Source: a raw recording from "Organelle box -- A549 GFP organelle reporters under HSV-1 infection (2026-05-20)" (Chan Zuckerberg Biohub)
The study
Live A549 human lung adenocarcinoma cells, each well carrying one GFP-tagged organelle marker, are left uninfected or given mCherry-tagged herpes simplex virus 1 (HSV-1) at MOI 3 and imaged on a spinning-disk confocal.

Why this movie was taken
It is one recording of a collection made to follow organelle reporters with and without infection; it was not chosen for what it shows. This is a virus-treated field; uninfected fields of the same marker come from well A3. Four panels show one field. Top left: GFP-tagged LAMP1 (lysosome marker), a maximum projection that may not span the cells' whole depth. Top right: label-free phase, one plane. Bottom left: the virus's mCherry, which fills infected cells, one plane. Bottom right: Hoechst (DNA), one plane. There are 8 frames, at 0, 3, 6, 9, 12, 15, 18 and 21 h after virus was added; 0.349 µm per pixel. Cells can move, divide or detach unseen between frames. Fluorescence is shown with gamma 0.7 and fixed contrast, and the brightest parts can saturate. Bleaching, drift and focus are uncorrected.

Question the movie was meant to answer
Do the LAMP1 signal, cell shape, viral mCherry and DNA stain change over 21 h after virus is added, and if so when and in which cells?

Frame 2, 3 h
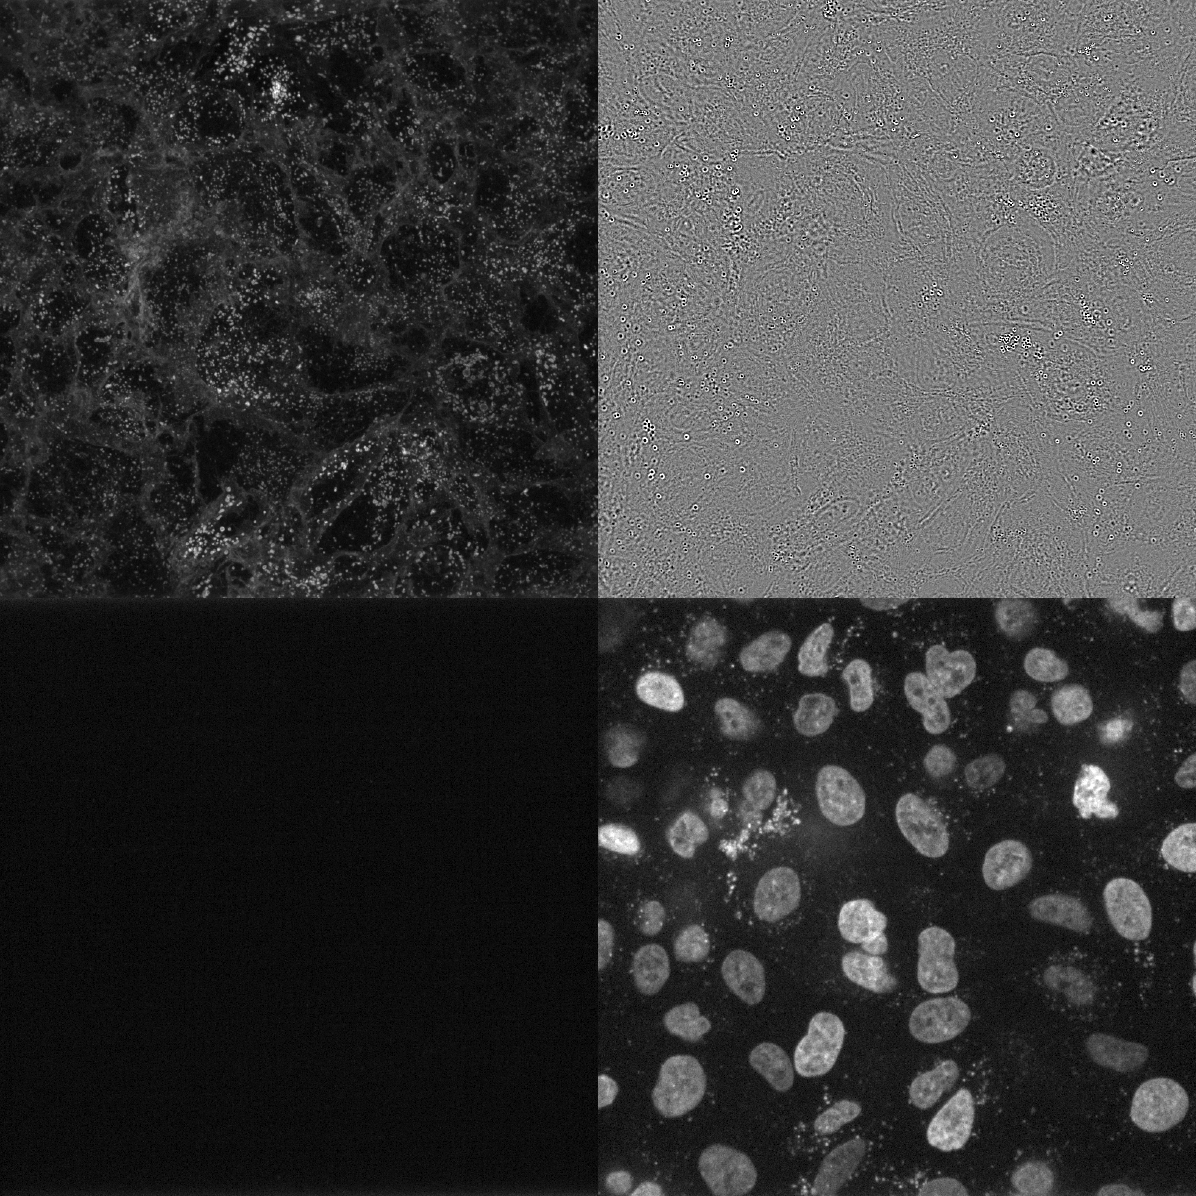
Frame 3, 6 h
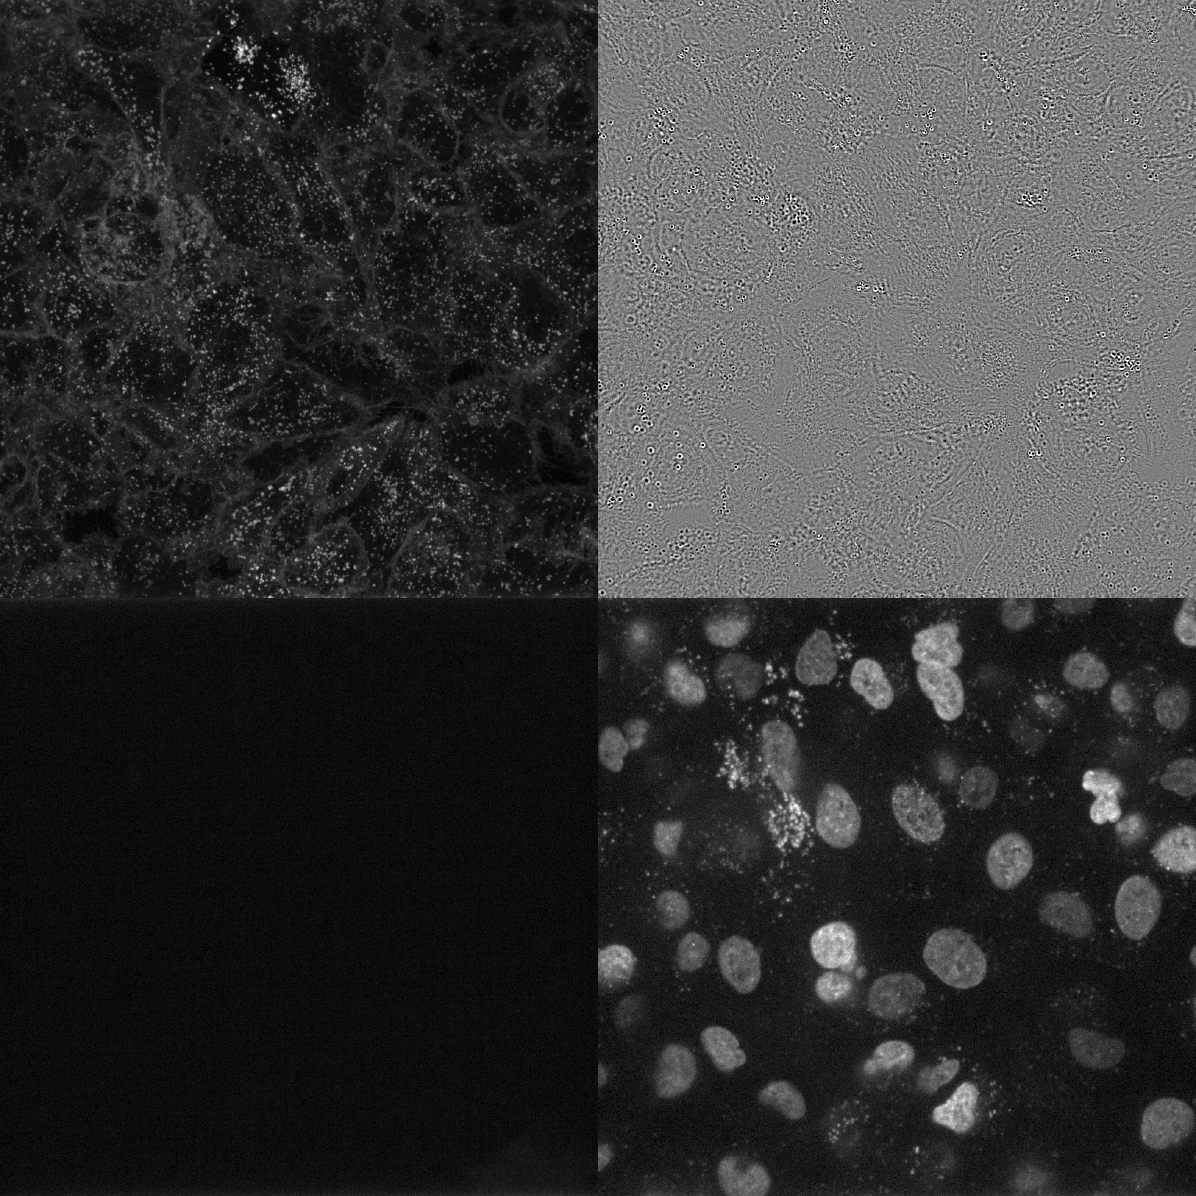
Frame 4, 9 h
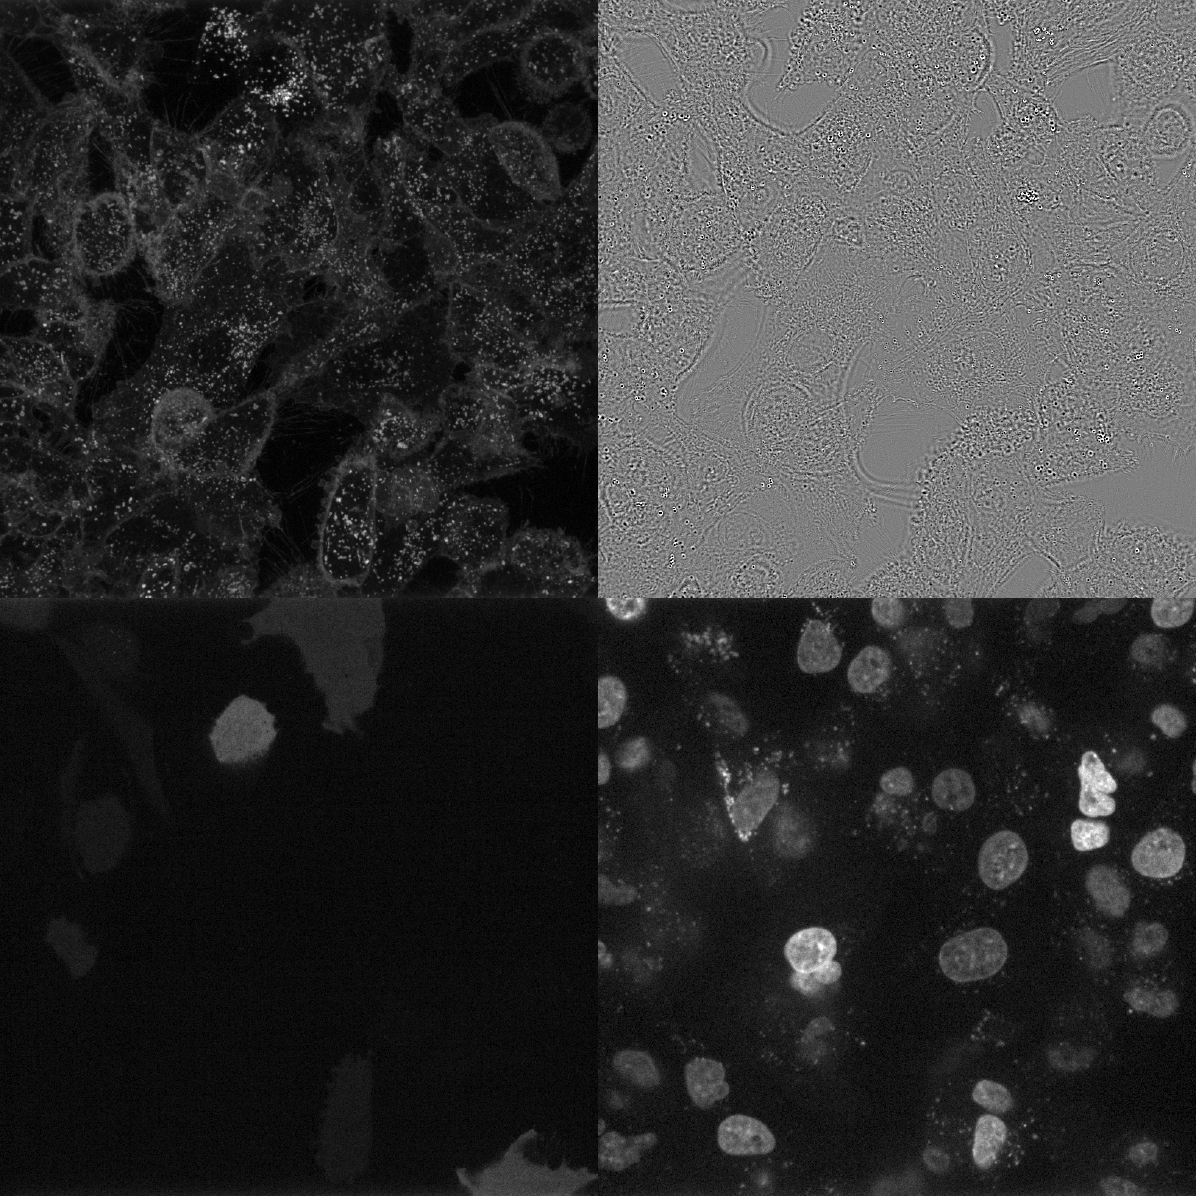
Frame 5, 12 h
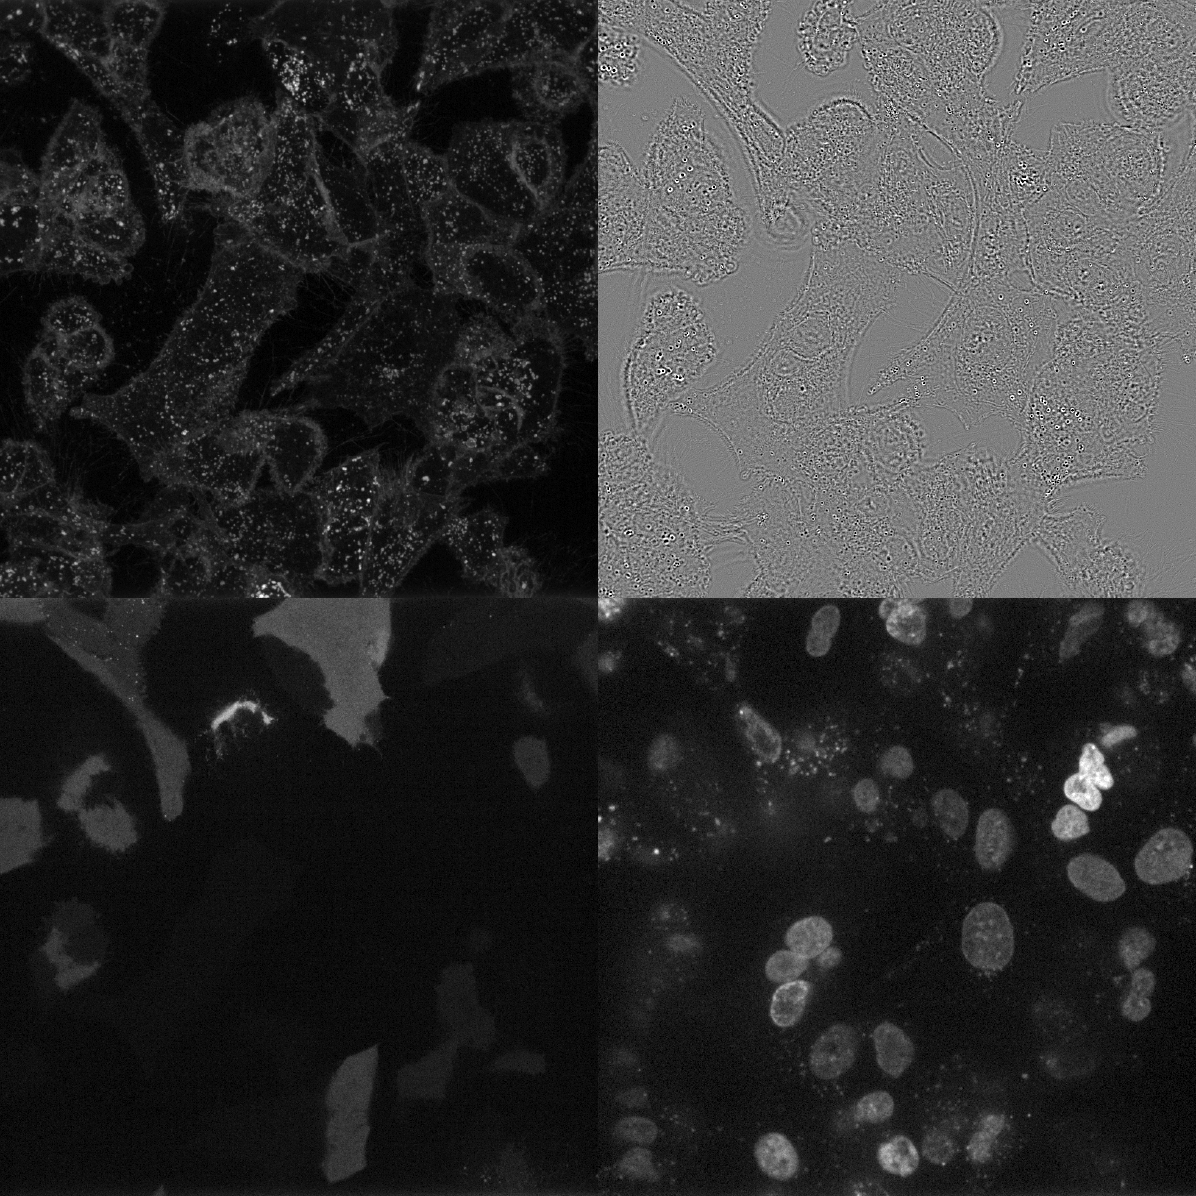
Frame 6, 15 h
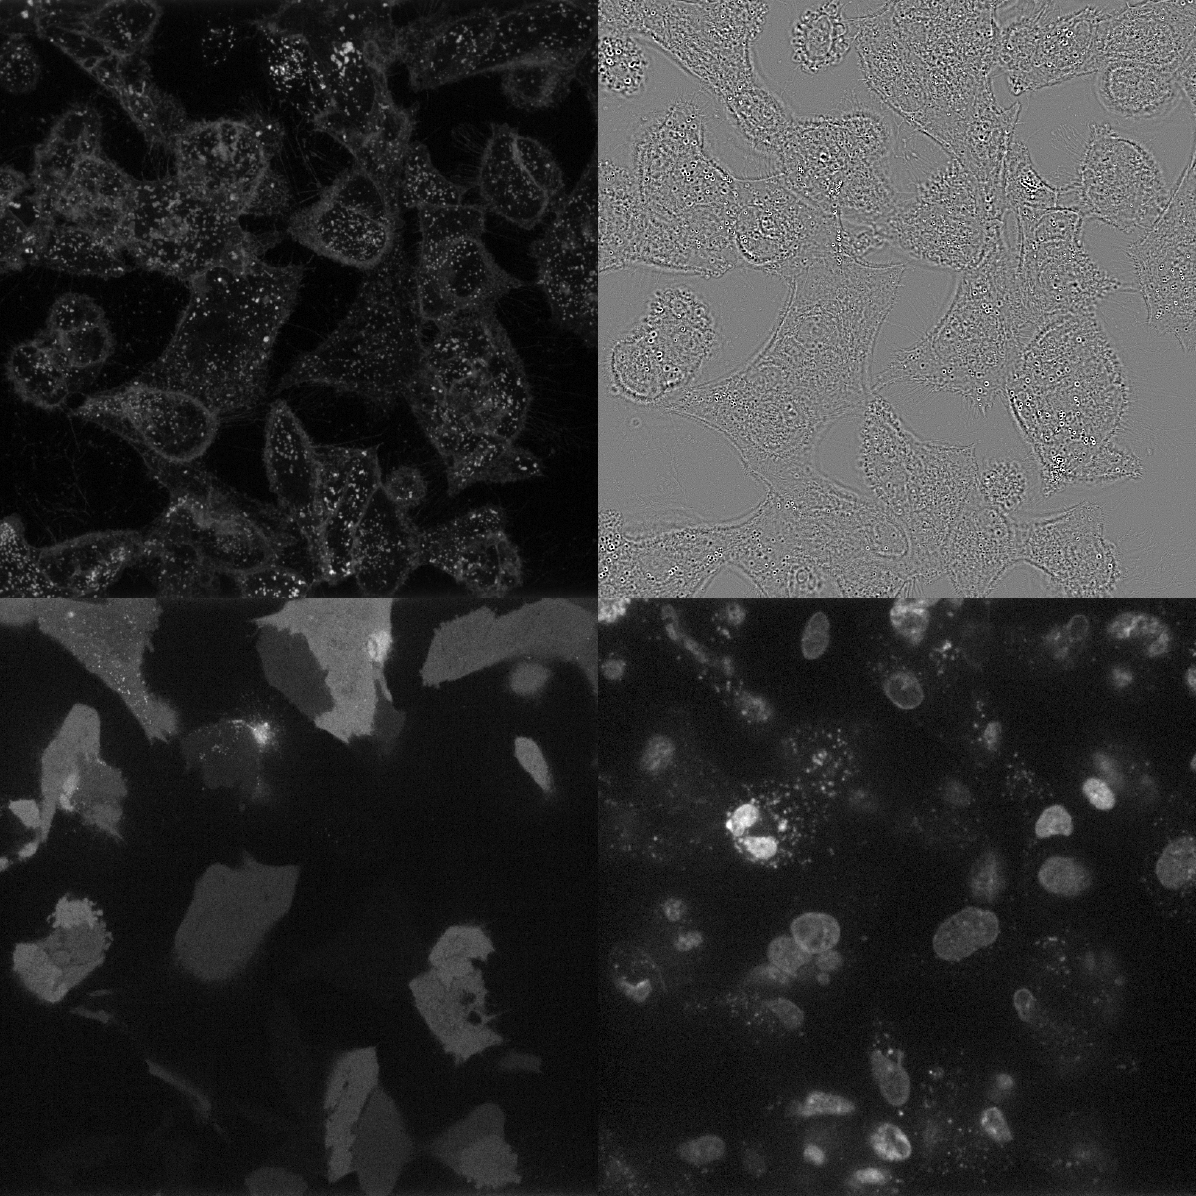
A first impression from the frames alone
The layer pulls apart before most cells have detectable viral reporter. Frames: gaps are under 1% of the field at 6 h, when one cell is barely positive. They reach about a tenth at 9 h, with roughly ten positive cells, and about a fifth at 12 h. LAMP1-marked retraction fibres span the gaps, and mCherry-dark cells also have rounded outlines. Per the notes, uninfected fields close their gaps over the same hours. Knowledge: HSV-1 immediate-early and early proteins act hours before an accumulated fluorescent reporter is visible. Inference: adhesion may fail in an early, reporter-silent phase, or infected cells may loosen their neighbours by mechanical pull or secreted signals. If the dark retracting cells never express virus, this would be a bystander effect.

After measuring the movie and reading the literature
Herpes-infected cell sheet opens before reporter glows
In four fields of one herpes-treated well, gaps had opened in the cell sheet by 9 h while 145 of 224 counted nuclei, including 84 of 141 near a gap, lay in cells without visible viral red signal; nearly all cells were red by 15-18 h, so a slow reporter is the likeliest reason, but whether the dark cells were already infected when the gaps opened was not tested.

The tests that would decide the cause could not be run: there is no immediate-early marker, no density-matched, inactivated-virus or inhibitor well, and frames are 3 h apart. What follows shows timing, not mechanism.

HSV-1 makes epithelial cells round up and let go of one another. The first reader noticed that this layer opens before most cells show viral mCherry. That holds at 9 h. Gaps rise in the main field from 0.3% at 6 h to 8.3% at 9 h and 18.6% at 12 h, and phase shows the same empty areas crossed by LAMP1-marked fibres. At 9 h, 145 of 224 interior nuclei in four infected fields were mCherry-dark, as were 84 of 141 near gaps. By 12 h only 56 of 217 were dark. Two uninfected fields closed their gaps, but started sparser; one became nearly confluent and stayed closed. All infected fields come from one well.

Reporter delay is the likeliest explanation. Red cells reach 201 of 218 nuclei at 15 h and 225 of 229 at 18 h, while main-field nuclear counts barely change from 9 to 15 h. Nuclei near gaps were more often red at 9 h than those far away (57/141 against 22/83), and 28 of 35 gaps had some red edge. Two hand-picked edge cells, dark at 9 h, became clearly red in 3-6 h.

Several measurements do not help this reading. Tracked dark edge nuclei were 39 of 41 red at 15 h, but that is the base rate for every nucleus, and half had been lost. They did not convert significantly sooner than distant ones (p=0.15-0.21). Red area was not enriched at edges at 9 h and was slightly low in three of four fields at 12 h; cell rims under-read mCherry even at 21 h, which may explain part. Seven of 35 gaps at 9 h had no red edge. Most gaps have both red and dark edges, as pulling by infected cells would also give. I therefore put reporter delay at about 70% and neighbour pull or signal at about 20%.

GFP is a projection and mCherry one plane, so some rounded cells may look dark through focus; phase makes the gaps themselves secure.

The record has no paper. The nearest work I opened stages single HSV-1-infected cells and finds actin change before a late reporter and rounding as it appears; onset spread above 3 h and contact breakage are also known. What remains new is a count of dark and red cells beside opening gaps in A549, a new case of known behaviour.

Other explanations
Pull or signal from infected neighbours on cells not yet infected: about 20% as the main cause. For: most gaps have both red and dark edges (28 of 35 at 9 h touch red, yet none is over 95% red), which pulling predicts as well; red area is not enriched at edges at 9 h (1.50, 0.79, 1.18, 0.96, all within null) and is slightly low in 3 of 4 fields at 12 h. Against: 7 of 35 gaps had no red edge at 9 h, so red neighbours are not always present (infected dark ones could be); nearly all cells later turn red, which excludes lasting bystanders as a main group but not cells infected after being pulled.
Density or handling effect (over-full layer peeling): about 7%. For: the infected well began denser, one well per arm. Against: nearly confluent A3_0 stayed closed to 21 h.
Detection artefact alone: about 3%. For: single mCherry plane, rim under-reading, one small sphere dark through 21 h. Against: phase confirms gaps and spread dark cells with visible nuclei border them.

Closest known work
Nearest, PMC7948757 (opened passages): dual-reporter HSV-1 at MOI 3 in HFF; actin changes begin in stage 2, before the late gC-mCherry signal, rounding usually comes in stage 3 as it appears, and stages are mixed at each time. Same: shape change around a late reporter's appearance. Differs: individual staged cells, not gap area or the reporter state of gap-edge cells. Left as new: only the layer-level count in A549, dark and red cells beside opening gaps.
PMC5671993 (opened passages): HSV-1 mCherry-NLS in Vero at MOI 5; onset differs by more than 3 h between cells. Same: asynchrony. Differs: CMV promoter, other cells, no layer gaps in the passages read.
PMC10317221 (opened passages): HSV-1 CPE is rounding and broken cell contacts; a mutant with late translational shutoff lacks CPE though all cells are reporter-positive at 20 h. Same: contact breakage is known. Differs: suggests late protein synthesis matters, against a purely early cause.
PMC5381265 (opened passages): FHV-1 impedance falls earlier at higher MOI while mock rises; infected cells migrate several hours after infection. Same: layer failure against mock. Differs: cat virus, no per-cell reporter comparison in the passages read.
PMC6249643 (opened passages): label-free imaging, including HSV-1-GFP in HeLa; HSV-1 change is late; no layer gaps in the passages read.

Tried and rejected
Gap loss as GFP dimming: rejected; phase shows the gaps and three cut-offs agree on the course. 'Gap-edge dark cells convert sooner': rejected as unproven, p=0.15-0.21. Conversion by 15 h as proof of infection at retraction: withdrawn, it equals the base rate. Edge-strip mCherry as the main measure: replaced by nuclear counts because the rim under-reads. Red area enriched at edges: not found at 9 h, slightly low in 3 of 4 fields at 12 h. Nuclear size as independent proof of infection in dark cells: not used; 121-139 um2 at 9 h against 180-198 in mock, but density, focus and segmentation differ. One hand-picked rounded cell (3.0, 3.6, 4.1, 11.0, 19.3) was dropped because its identity at 12 h is uncertain.

